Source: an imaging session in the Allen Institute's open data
# A motionless grating drives moving activity in mouse visual cortex

For fifteen minutes a mouse faced stripes that stood still for about seven seconds at a time. Its visual cortex did not stand still. The stripes lit up one group of neurons, the activity crept slowly towards neighbouring members of the group, and then, with nothing changing on the screen, it leapt to a different group. This happened about 100 times, almost always while the animal was moving.

The likely reason is that these neurons report where the light and dark bars fall on the retina, and the eye keeps moving. No eye measurements were available, so that explanation is an inference. If it is right, it shows a difficulty the animal faces at the start of training. It must learn that a change on the screen means water, while its own gaze produces similar upheavals in the same cortex about ten times a minute.

## The circuit and the experiment

Primary visual cortex receives input from the eye by way of the thalamus. That input arrives mainly in layer 4 and passes up to layers 2 and 3. Textbooks describe two kinds of orientation-selective neuron there. Simple cells have separate zones for light and dark, so they respond only when stripes sit in the right position, or phase. Complex cells respond to their orientation wherever the stripes fall.

The mouse was a 12-week-old female whose excitatory and inhibitory neurons both carried a calcium indicator, jGCaMP8s, concentrated in the cell body. Eight planes, each 400 µm wide and from 40 to 320 µm deep, were imaged about 9.5 times a second. They held 2,822 neurons, not counting 23 probable duplicates. Activity is given as ΔF/F, the fractional rise in fluorescence.

The session was the introductory stage of a change-detection task (Garrett and colleagues, eLife, 2020). A static grating switched between vertical and horizontal 122 times, every 6 to 12 seconds, with no gap. A drop of water followed each switch by 0.15 s, whatever the mouse did. Each orientation came in two versions, one turned half a circle from the other, which presumably swapped the light and dark bars. The mouse was head-fixed on a wheel and moved for 85% of the time. No licks were recorded, so it is unknown whether she drank.

## 1. Each orientation is represented by a ring of activity patterns

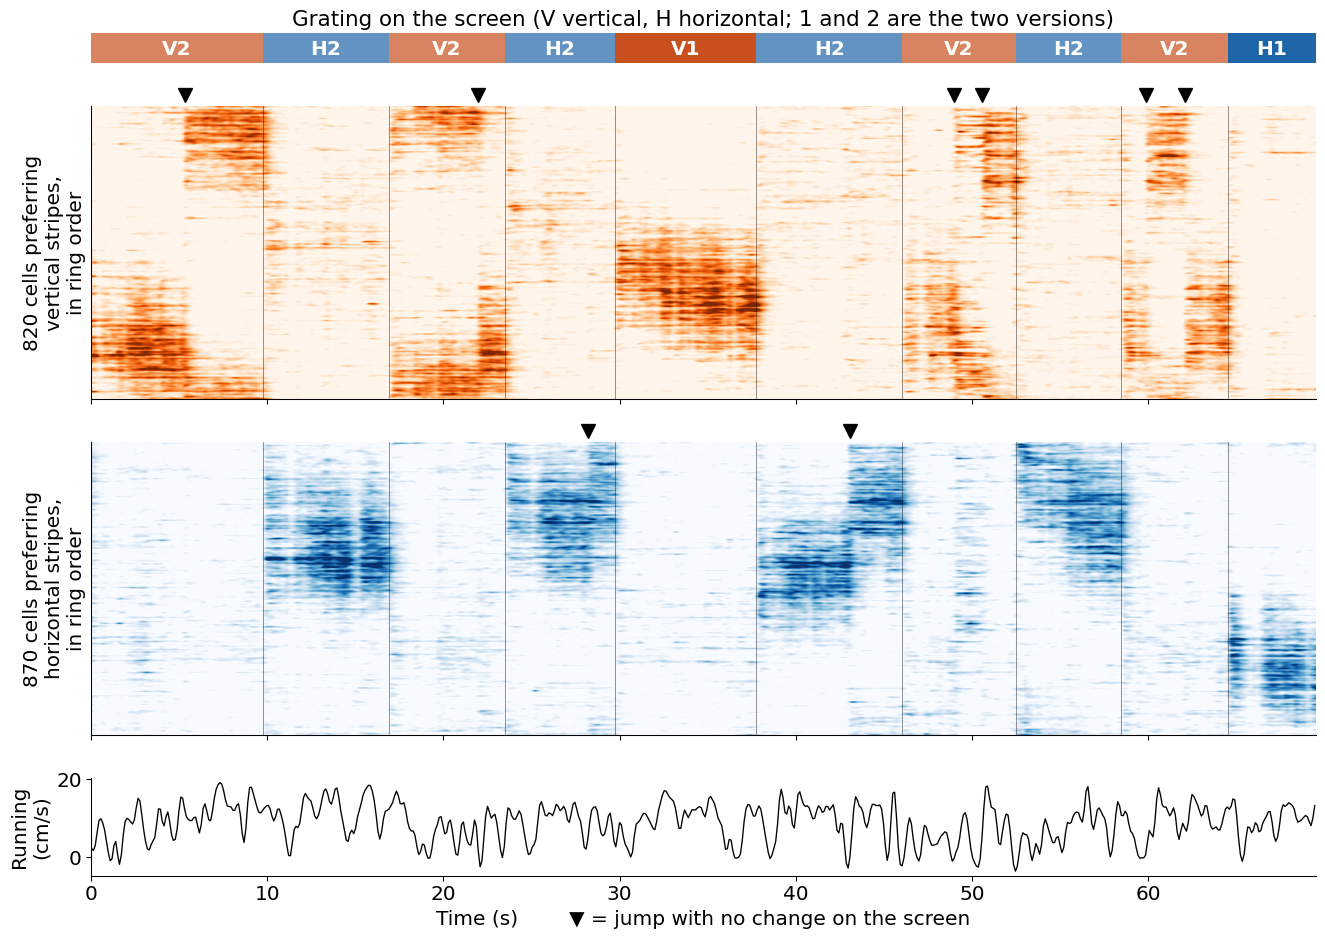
Vertical and horizontal stripes drove largely separate neurons, and the population identified the orientation on every held-out presentation. But a grating never engaged all the cells that preferred its orientation. Those cells can be arranged in a circular order, and at any moment only one band of the circle was active. In the 70 seconds shown above, the same vertical grating appears four times and the band takes several different places.

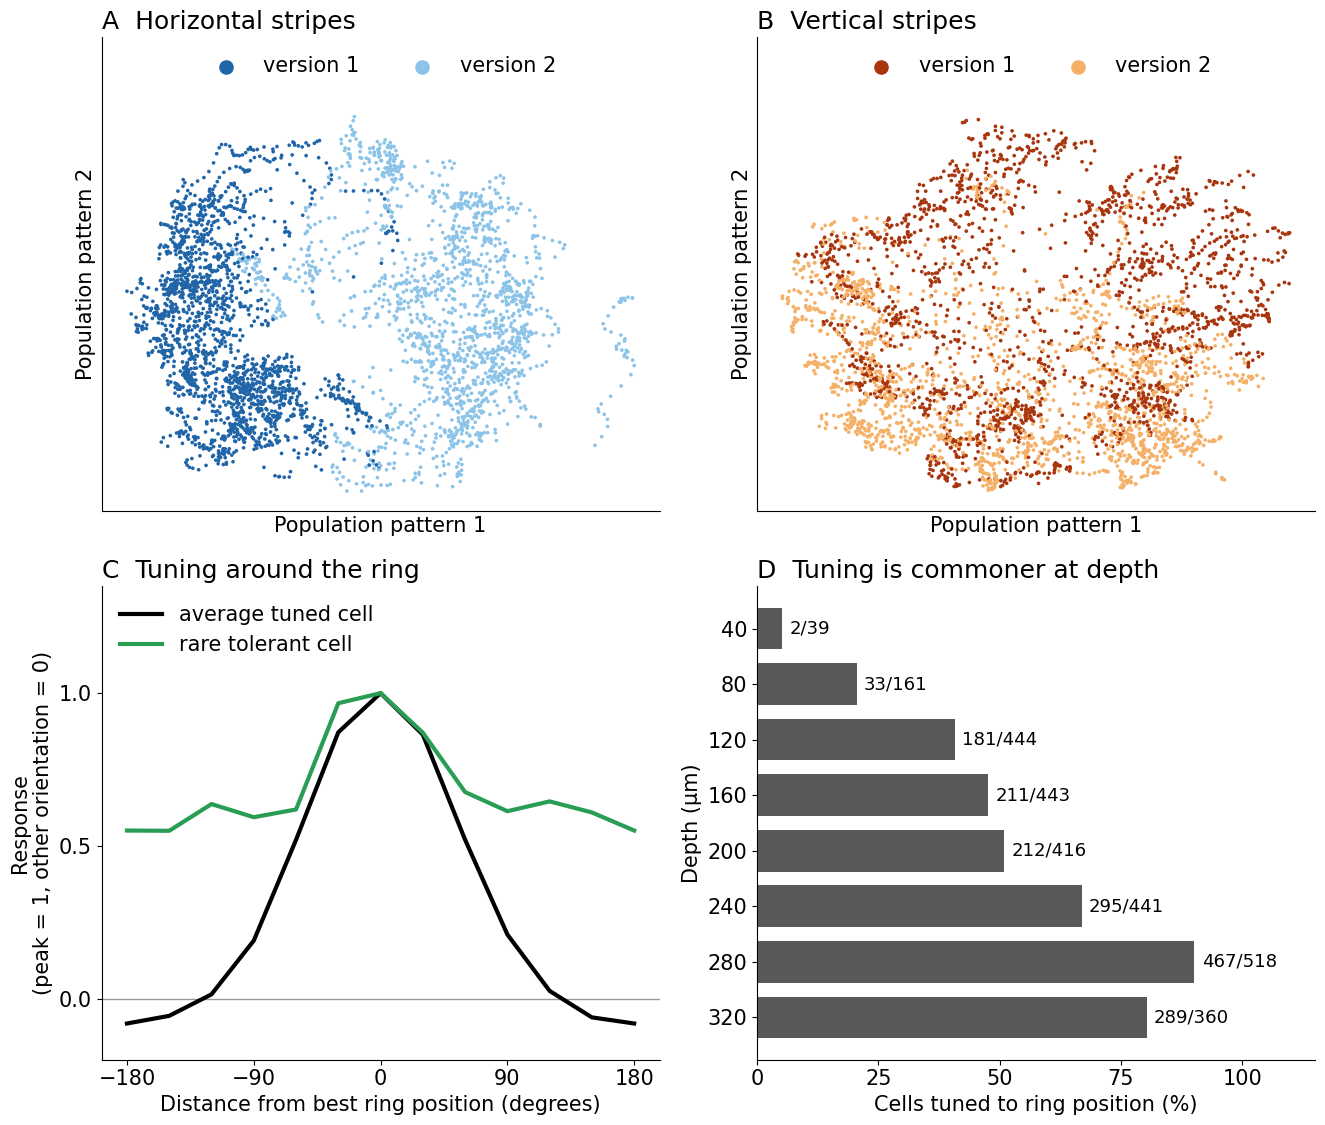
In panels A and B, each dot is the population's state at one moment, along its two strongest patterns (about a sixth of the variance). For horizontal stripes the states form a ring. The two versions of the grating occupy opposite sides, with their centres 178° apart, and each is spread along a broad arc. For vertical stripes the ring is more filled in, and both versions reach most of the way round.

Upper and lower cells shared this position. Cells at 40–200 µm and cells at 240–320 µm agreed on it to within a median of 7° for horizontal stripes and 9° for vertical. Mismatched moments of the same grating differed by 55° and 83°.

Ring position also predicted single neurons better than the stimulus did. Averaged over all cells, knowing which of the four gratings was on the screen explained 9% of the variance in activity on held-out presentations. Knowing the orientation and the ring position, taken from cells in other planes, explained 17%. Running and slow change over the session together explained 1–2%. A good part of what looks like unreliable responding is therefore an orderly response to something the stimulus record leaves out.

Stripe phase is the natural candidate. It is circular, and swapping light for dark moves it by half a cycle. It is not the whole story, however. Ring position barely distinguished the two vertical versions (58% correct), yet the full population did so 90% of the time. The cells evidently register something more, perhaps the screen's edges or the direction of gaze itself.

## 2. Nearly every well-driven cell cares where the stripes are

In all, 1,690 neurons (60%) were tuned to ring position, meaning that it explained at least five percentage points more of their variance than orientation alone. With the timing scrambled, about 0.1% passed. The fraction stayed at 60% after allowing for running and for the fluorescence surrounding each cell. Of the tuned cells, 820 preferred vertical stripes and 870 horizontal.

Their tuning was strong (panel C). On held-out presentations the average response stayed above half its peak over 127°, about a third of the cycle. At the opposite position it vanished. For a typical cell, the right orientation in the wrong place was no better than the wrong orientation.

Cells that behaved like textbook complex cells were very rare. Of 1,573 neurons whose activity was well predicted by the grating and the ring, only four to seven kept at least half their response at every position. The clearest lay just 80 µm deep. It held 0.8–1.4 ΔF/F for vertical stripes at any position, and about 0.1 or less for horizontal stripes. Cells that need moving stripes or respond only briefly would be missed here, so this is not a census of complex cells.

Tuning became much commoner with depth (panel D). It was present in 41% of cells at 120 µm, 51% at 200 µm, 90% at 280 µm and 80% at 320 µm. Signal quality accounts for only part of this. Among the quarter of cells with the strongest signals, the fraction still rose from 67% at 120 µm to 94% at 280 µm. A similar rise in responsiveness towards layer 4 is known (O'Herron and colleagues, eNeuro, 2020). The deepest planes probably approach that layer, where thalamic inputs for light and dark could impose phase tuning directly.

Preferences formed no clear map. Cells of the same orientation within 25 µm of each other differed in preferred position by 87° on average, against 90° for random pairs. A small patch of cortex holds detectors for every ring position, intermingled.

## 3. The active band jumps and drifts as an eye would

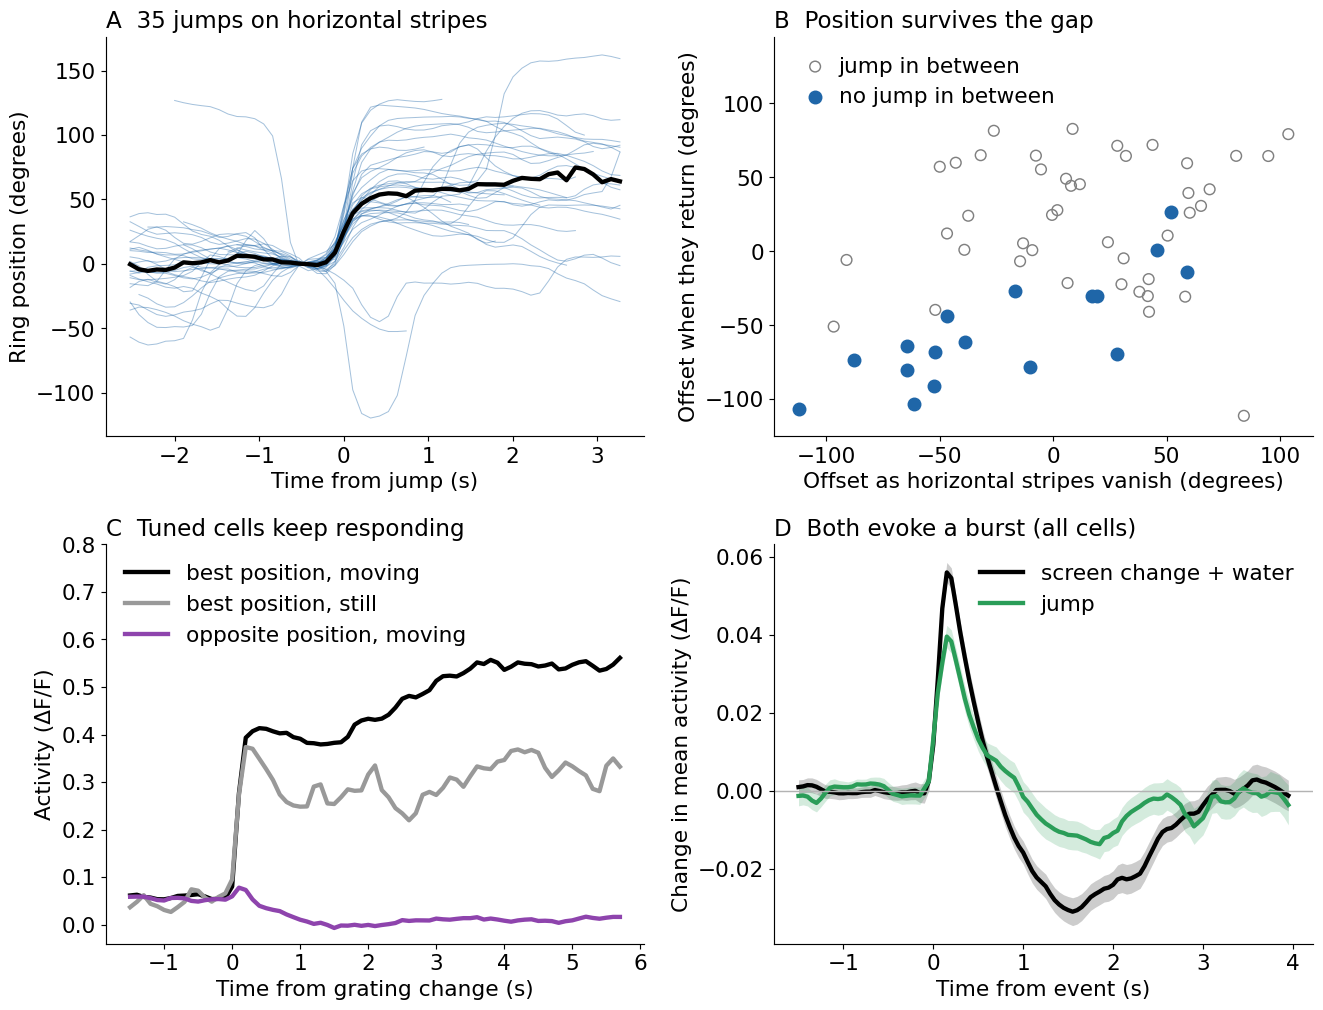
Jumps of at least 35° around the ring interrupted 71 of the 123 presentations. Each was largely complete in half a second, and the new pattern usually persisted (panel A). When the upper planes jumped, the lower planes shifted too in 93% of cases, compared with 15% of all moments.

Jumps were tied to body movement. They occurred 9.6 times a minute while the mouse moved. In 109 s of stillness, when about 15 would be expected, there were one to four, depending on how the ring is read. Jumps tended to come as she picked up speed after a brief falter. The wheel gained 3.4 cm/s across a jump, against 0.4 cm/s at comparable moments.

The two orientations behaved differently. Vertical stripes produced 66 jumps with a median size of 113°. Horizontal stripes produced 35, with a median of 54°. Saccades, the rapid movements of the eye, run mostly sideways in head-fixed mice and accompany attempted head turns (Zahler and colleagues, eLife, 2021). A sideways movement carries the eye across vertical stripes but mostly along horizontal ones, which would give this asymmetry. If one stripe cycle spanned 25° of visual angle, as in the published protocol, the median jumps correspond to about 4° up or down and 8° sideways. The sideways figure is only a floor, because a ring cannot count whole turns and those jumps were as large as random landings would be.

On horizontal stripes the motion was a sawtooth. Of the 35 jumps, 32 went the same way round. Between jumps the band crept back the other way in 46 of 53 stretches, at a median of 4° of ring per second. It tended to creep faster the further it had been displaced. This resembles an eye that is flicked away from its resting position and slowly relaxes.

The strongest evidence comes from what happened when the stripes went away (panel B). Horizontal stripes were replaced by vertical ones for six seconds or more, and the horizontal cells fell quiet. When horizontal stripes returned, the band's offset from its usual place for that version resembled its earlier offset (rank correlation 0.78, 17 cases). But if the *vertical* cells had jumped in the meantime, the relationship was lost (0.10, 43 cases). The same test on the vertical ring gave a weaker effect in the same direction. Something outlasts the stimulus and is shared by two largely separate sets of neurons, and the direction of gaze is the simplest thing that fits.

Movement of the brain under the microscope fits poorly. The lasting changes at a jump had nearly four times the variance in cells preferring the displayed orientation as in the cells mixed among them. The focus ended within 1.5 µm of where it began.

## 4. After an opening burst, the response to a still image persists

Responses to unchanging images are usually expected to adapt. Here they did so only briefly. On presentations without a jump, with the mouse moving, tuned cells at their best position averaged 0.41 ΔF/F in the first second and 0.55 after five seconds (panel C). Fluorescence builds and decays more slowly than firing, so that trace hides an opening burst. Allowing for the lag, estimated firing in the first quarter second was roughly two to three times its level at five seconds. It fell within half a second and then partly recovered. The lasting response was no afterglow of the indicator, since the cells lost half of it about 0.4 s after their grating left.

Those cells were recognised by their sustained responses, but activity also persisted in the population at large. About 6% of all cells exceeded 0.5 ΔF/F in the first second, and as many did after five seconds. The membership changed, though. Only about 40% of the early responders were still above that level at the end, whereas about 70% of late responders stayed above it from one second to the next.

The cortex thus sustained its activity while passing it between cells. Slow drift of the eye would do this by continually refreshing the image. So might the circuit itself, since mouse visual cortex is known to contain both cells that weaken and cells that strengthen during stimulation (Heintz and colleagues, Nature Communications, 2022). The late rise coincided with recovery from the dip and slowing described next, and was much smaller when the mouse was still.

## 5. Jumps and real changes evoke similar bursts

A switch on the screen produced a burst that began within about 50 ms and was near its peak by 90 ms, before the water arrived. Half of all neurons responded to at least one direction of switch. The burst did not shrink over the session.

Jumps produced a burst about 70% as large, 0.040 against 0.056 ΔF/F averaged over all cells (panel D). A set of 249 neurons responded to switches in both directions and so might seem good detectors of the rewarded event. Yet 150 of them also responded to jumps, which drove the set about half as strongly. The amount of activity alone would be a poor guide to reward. The dependable cue is the handover between vertical and horizontal cells.

What followed the burst differed more. One to two seconds after a real change, mean activity dipped 0.026 below its earlier level, compared with 0.010 after a jump. If she was running, the mouse also slowed, from 13.4 to 7.5 cm/s on average. Slowing does not fully explain the dip. It was still 0.021 after 18 changes when she kept her pace, and similar slowdowns at other times brought no dip. Both dip and slowing did weaken in the last third of the session. Delayed inhibition is a plausible cause, but water accompanied every change, so visual and reward effects cannot be separated.

Two small groups stood out. Nineteen neurons went against the dip. They peaked half a second after a switch in either direction and declined over several seconds. They might pass for reward cells, except that 13 also responded to unrewarded jumps. They were about three times as active during movement as during stillness. One guess is that they are somatostatin interneurons, whose responses to large stimuli grow with running (Dipoppa and colleagues, Neuron, 2018).

Four other neurons responded to jumps on both orientations but not to real changes. They may simply detect the image sweeping across the retina. Or they may carry the non-visual saccade signal that the pulvinar, a thalamic nucleus, is known to send to this area (Miura and Scanziani, Nature, 2022). Such a signal could help the animal discount changes it causes itself.

## 6. Movement strengthens responses, and stillness has its own cells

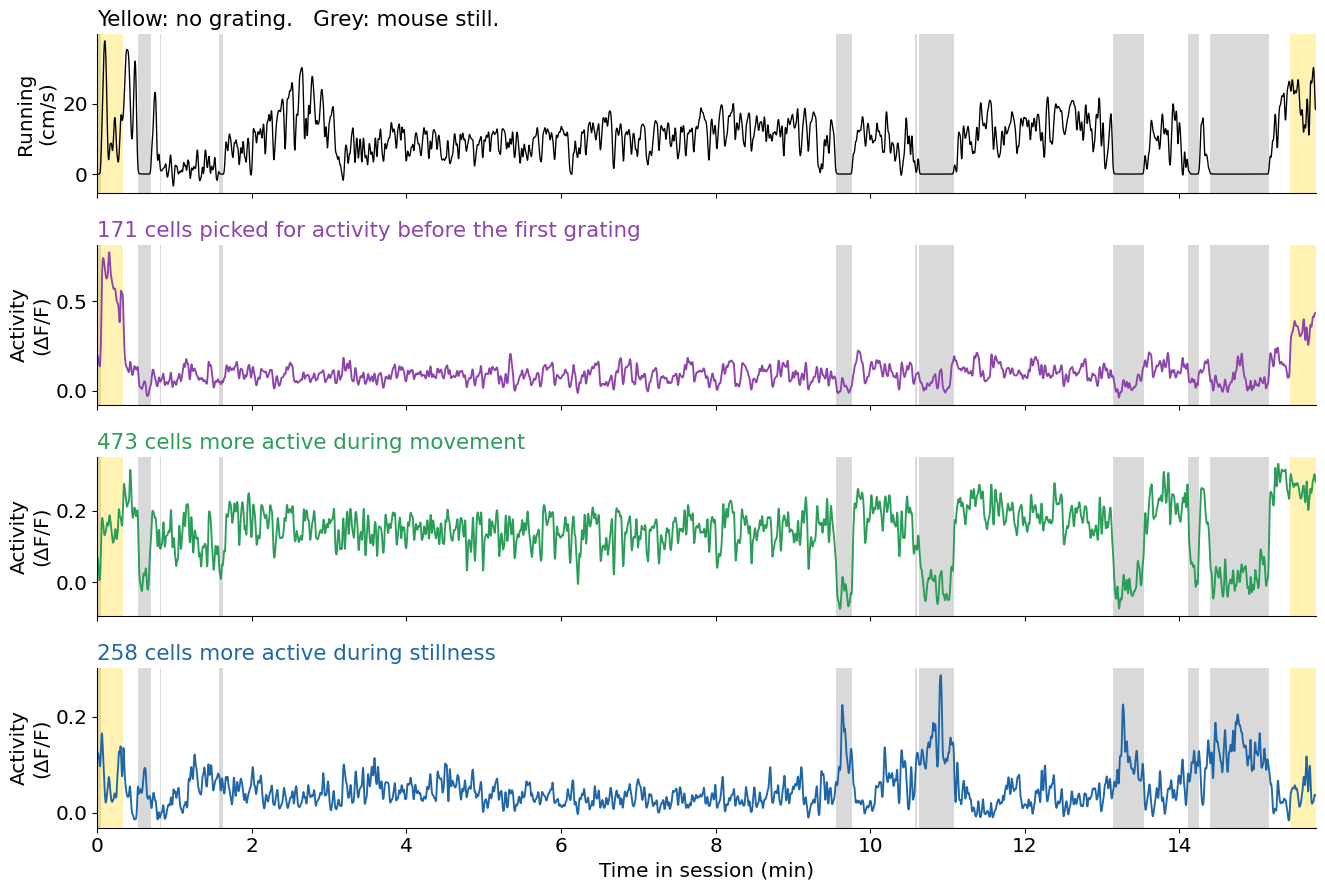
At a matched ring position, tuned cells responded about 1.6 times as strongly during movement as during stillness (0.45 against 0.28 ΔF/F), and 73% of those that could be compared showed an increase. This is the familiar gain that comes with locomotion. Stillness totalled only about two minutes, mostly late, but the gain held within that part of the session. The ring itself survived rest: upper and lower cells agreed to within 9° during stillness and 8° during movement.

Overall, 473 neurons (17%) were reliably more active during movement and 258 (9%) during stillness. The stillness cells were concentrated in the upper planes, making up 16% of neurons at 120 µm and 4% at 280 µm. They rose in all five long rests late in the session, to 0.10–0.14 ΔF/F from 0.04. They hardly rose during a ten-second halt just after the second reward (0.05). They may therefore follow low arousal rather than immobility, if that early halt was an alert freeze.

Gaze is a rival explanation for some of these cells. The horizontal ring settled about 70° away from its usual position during rest. A neuron could appear to prefer stillness simply because the resting eye puts the stripes where that neuron responds best.

## 7. Some neurons are most active when the stripes are gone

The recording included 20 seconds before the first grating and 20 after the last, presumably with a blank screen. In the opening period, 171 neurons (6%) were clearly more active than in any equally long stretch of gratings. They averaged 0.60 ΔF/F, then sank to about 0.10 for fifteen minutes. When the gratings ended they rose again, to 0.35, while the rest of the population was unchanged on average. The mouse ran through most of both periods, but running alone did not drive these cells, since fast running in front of gratings left them at 0.11.

The closing period had its own, larger set of 265 such cells, which switched on within about 0.3 s of the last grating's end at a nearly constant running speed. They were still strongly active 20 s later. Only 73 cells belonged to both sets, so the response to an empty screen may depend on recent history, or the two screens may have differed.

High-contrast stripes probably hold these cells down through inhibition. Suppression by contrast is known in VIP interneurons, and many layer 2/3 excitatory cells prefer low contrast (Millman and colleagues, eLife, 2020). Neither type can be identified here.

Finally, 469 neurons (17%) showed no tuning to the gratings and no response to their changes. They made up 28% of cells at 120 µm but only 4% in the two deepest planes. Many followed movement or the empty screen. That leaves 272, a tenth of the population, related to nothing measured. Their signals may simply be too faint, or they may need features that two orientations of coarse stripes do not contain.

## What this session can and cannot say

This is one patch of cortex in one mouse, and it shows no clear sign of learning. It does show that most of these neurons share a circular variable that jumps, drifts and persists across stimuli. That the variable is stripe position on the retina is a well-supported inference, which eye tracking could test directly. If it holds, any later change in these cells' responses over training will have to be distinguished from a change in where the mouse looks.

